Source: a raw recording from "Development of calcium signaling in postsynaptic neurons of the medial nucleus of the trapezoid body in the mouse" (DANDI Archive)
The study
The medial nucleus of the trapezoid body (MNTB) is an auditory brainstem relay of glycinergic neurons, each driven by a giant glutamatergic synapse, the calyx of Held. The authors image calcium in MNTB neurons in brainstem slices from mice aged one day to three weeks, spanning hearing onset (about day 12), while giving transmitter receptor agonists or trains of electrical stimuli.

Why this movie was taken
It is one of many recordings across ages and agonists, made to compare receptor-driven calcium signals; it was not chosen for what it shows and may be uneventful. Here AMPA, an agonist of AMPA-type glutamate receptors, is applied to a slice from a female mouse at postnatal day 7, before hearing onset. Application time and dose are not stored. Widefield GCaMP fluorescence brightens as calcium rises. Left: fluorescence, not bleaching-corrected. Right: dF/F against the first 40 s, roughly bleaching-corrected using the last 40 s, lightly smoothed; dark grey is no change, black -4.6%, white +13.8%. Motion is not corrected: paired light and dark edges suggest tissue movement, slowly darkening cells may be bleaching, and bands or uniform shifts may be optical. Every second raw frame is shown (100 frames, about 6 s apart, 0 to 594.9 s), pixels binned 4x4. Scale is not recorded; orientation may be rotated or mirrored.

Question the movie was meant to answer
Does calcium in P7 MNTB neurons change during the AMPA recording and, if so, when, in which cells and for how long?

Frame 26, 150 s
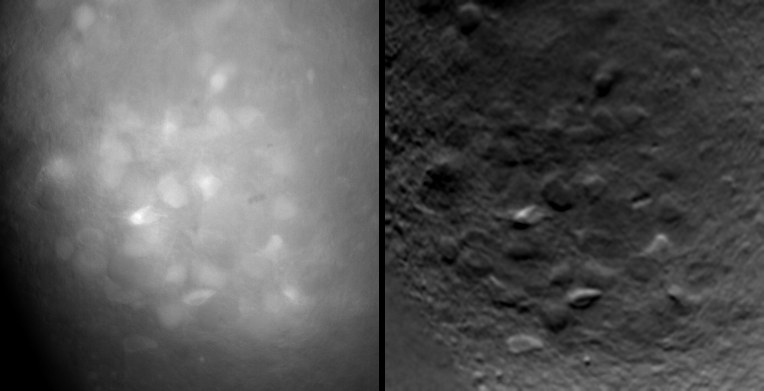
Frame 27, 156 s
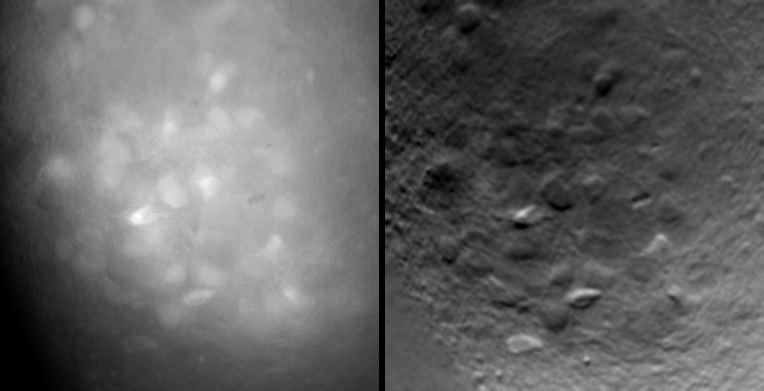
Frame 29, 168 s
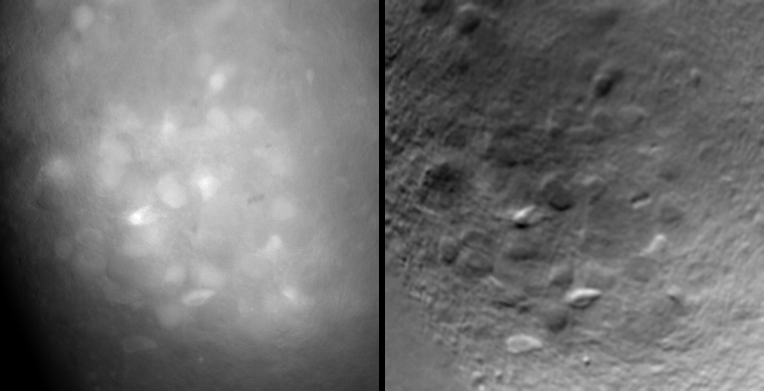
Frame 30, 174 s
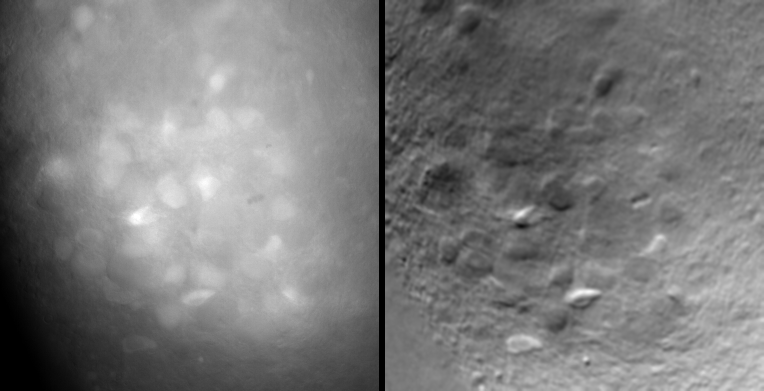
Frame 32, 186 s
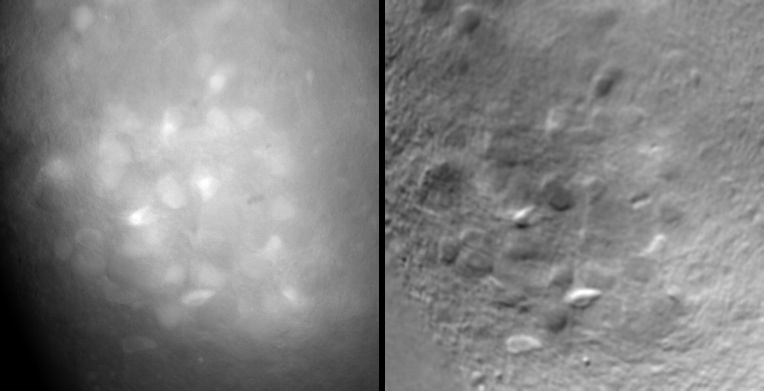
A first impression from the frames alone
The broad rise and the single-cell calcium rises separate in time. Seen: the glow starts at one margin near 150 s, crosses the field in about 30 s and crests near 190-220 s. Individual somata start one by one from 150 to about 409 s, several after the glow has stopped rising, and each ramps over 20-30 s, plateaus briefly and declines slowly. Inference: the glow and the cell rises may have different sources. The glow could be neuropil, glia or deep cells tracking drug arrival. The late somatic rises could be threshold-like, as slow depolarization finally opens voltage-gated channels, stores release calcium, or transmitter from excited neighbours reaches a cell. Simple receptor activation by a bath drug would be expected to start cells more closely together.

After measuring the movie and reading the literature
Some neurons answer AMPA minutes after neighbours
In one brainstem slice from a one-week-old mouse given AMPA, the tissue glow spread across the field in about half a minute, but 9 of 13 measured nerve cells made their main calcium rise more than 30 seconds after the glow around them, one about three minutes later, while in four of five other recordings cells and glow rose together.

What cannot be tested here comes first: there is no blocker, voltage record, vehicle or drug timing, so the cause stays open, and the clear case is one slice.

The diffuse fluorescence starts near 150 s at the lower right and reaches the upper left 20-35 s later, as drug washing in would. After drift correction and subtraction of a local annulus, 13 somata have their own rises, with onsets from 145 to 328 s. In 9 of 13 the half-rise lags the surrounding glow by more than 30 s (7 of 11 without two doubtful cells). Half-times scatter by 51 s against 11 s for the glow, and correcting for glow time removes none of that.

In six cells picked because late, the light belonging to the soma then rose 1.7-2.3-fold and fell back with half-times of 72-168 s. They were not all silent before: in five of six this excess had already risen 4-16% while the surround rose 8-10%. A small early response followed by a large late one is therefore possible; only the latest cell shows none. The first report's last onset, 409 s, becomes 328 s, and rises last 10-60 s.

Could the handling produce this? Sampling is every 6 s, far finer than the lags; binning and 8-bit display cannot delay one cell. Widefield projection sums depths, which makes the glow and could mask small early responses. Selecting cells by local contrast favours cells that differ from the glow, but the same selection was used on every movie. A falling annulus can feign a rise, yet the six cells' own excess rose in raw units. Focus worsens through the movie, making some sustained traces doubtful, and the latest cell's bright area shrinks; its rise and fall without a drift jump argue for calcium.

The same detector finds 10 of 13 late steps here, but 1/17 in another P7 AMPA slice, 0/35 with NMDA in the same animal, and 0/42 and 0/15 at P21. A third P7 AMPA slice has staggered rises, but drift spoils its count. Lag is thus not a general P7 feature.

I favour threshold-like recruitment at about even odds: the authors note desensitization, possible voltage-gated channel contribution and spiking in one of four P7 cells. Slice stress, released transmitter and uneven access remain. GlyT2-driven GCaMP makes glia an unlikely glow source.

The paper averages 8-12 cells; I found no onset analysis, though Fig 2A, not viewable, plots individual traces. Delayed agonist responses are known in hippocampus (PMC12839610) and cortical culture (PMC9313431). What is left is one MNTB example, and a warning that uncorrected soma traces mix glow with the cell's own response.

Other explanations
1) Partial, reversible calcium deregulation, store release or stress in a struggling slice (about 25%): for, stochastic delays, tissue displacement near 180 s, a single clear slice; against, half-falls of 72-168 s, unlike classical irreversible deregulation.
2) Release from excited neighbours, or shunting by released glycine/GABA (about 10%): for, precedent PMC12839610, and touching cells c then d rise in order; against, onset difference unrelated to distance (rho 0.15, p 0.19; weak).
3) Uneven or slow drug access (about 10%): for, a real front exists and dosing is unrecorded; against, the front spans 20-35 s, and i, near the early margin, is latest.
4) Focus drift or motion (about 5% for the set, more for e, j, p): for, 5.7 px drift, focus measure falls from about 21 to 14, cell i's half-maximum bright area shrinks 504 to 270 px (neighbour j dropping out of the mask is a possible but untested reason); against, transients reverse while drift is monotone, i brightens without a drift jump, k's outline is unchanged, controls only decline.

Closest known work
Nearest: PMC12839610 (opened, passages): hippocampal cultures and slices; domoic acid, a kainate/AMPA agonist, gives immediate calcium rises in some neurons and about 80 s delayed ones in others, explained by early GABA release and threshold depolarization. Same: staggered onsets under one bath agonist. Different: hippocampus, two cell classes, domoate. Left as new: only the cell type, agonist and the contrast with the diffuse glow, in one slice.
PMC9313431 (opened, passages): delayed calcium deregulation after 100 uM glutamate in cortical culture, stochastic timing per neuron. Different: usually irreversible, toxic exposure.
PMC11232372 (opened, passages): calcium-loaded damaged neurons near the surface of neonatal slices; caution on slice health.
PMC13679670 (source, opened): same cells and drug, averaged.
PMC3490774, PMC6788192: search results only, not opened.

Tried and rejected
Raw ROI traces mislead: late cells show a first 8-10% rise that is mostly the glow. Complete early silence was not kept: somatic excess rose 4-16% before the step in 5 of 6 late cells. Steps in rec_16244280 after about 260 s rejected as drift-driven; late candidates in rec_16244185 and rec_16244189 are lasting baseline shifts. Bright structures at (143,217) and (275,246) gave false early steps. Rules by position, brightness or neighbour distance not found. Edge sharpness uninformative.

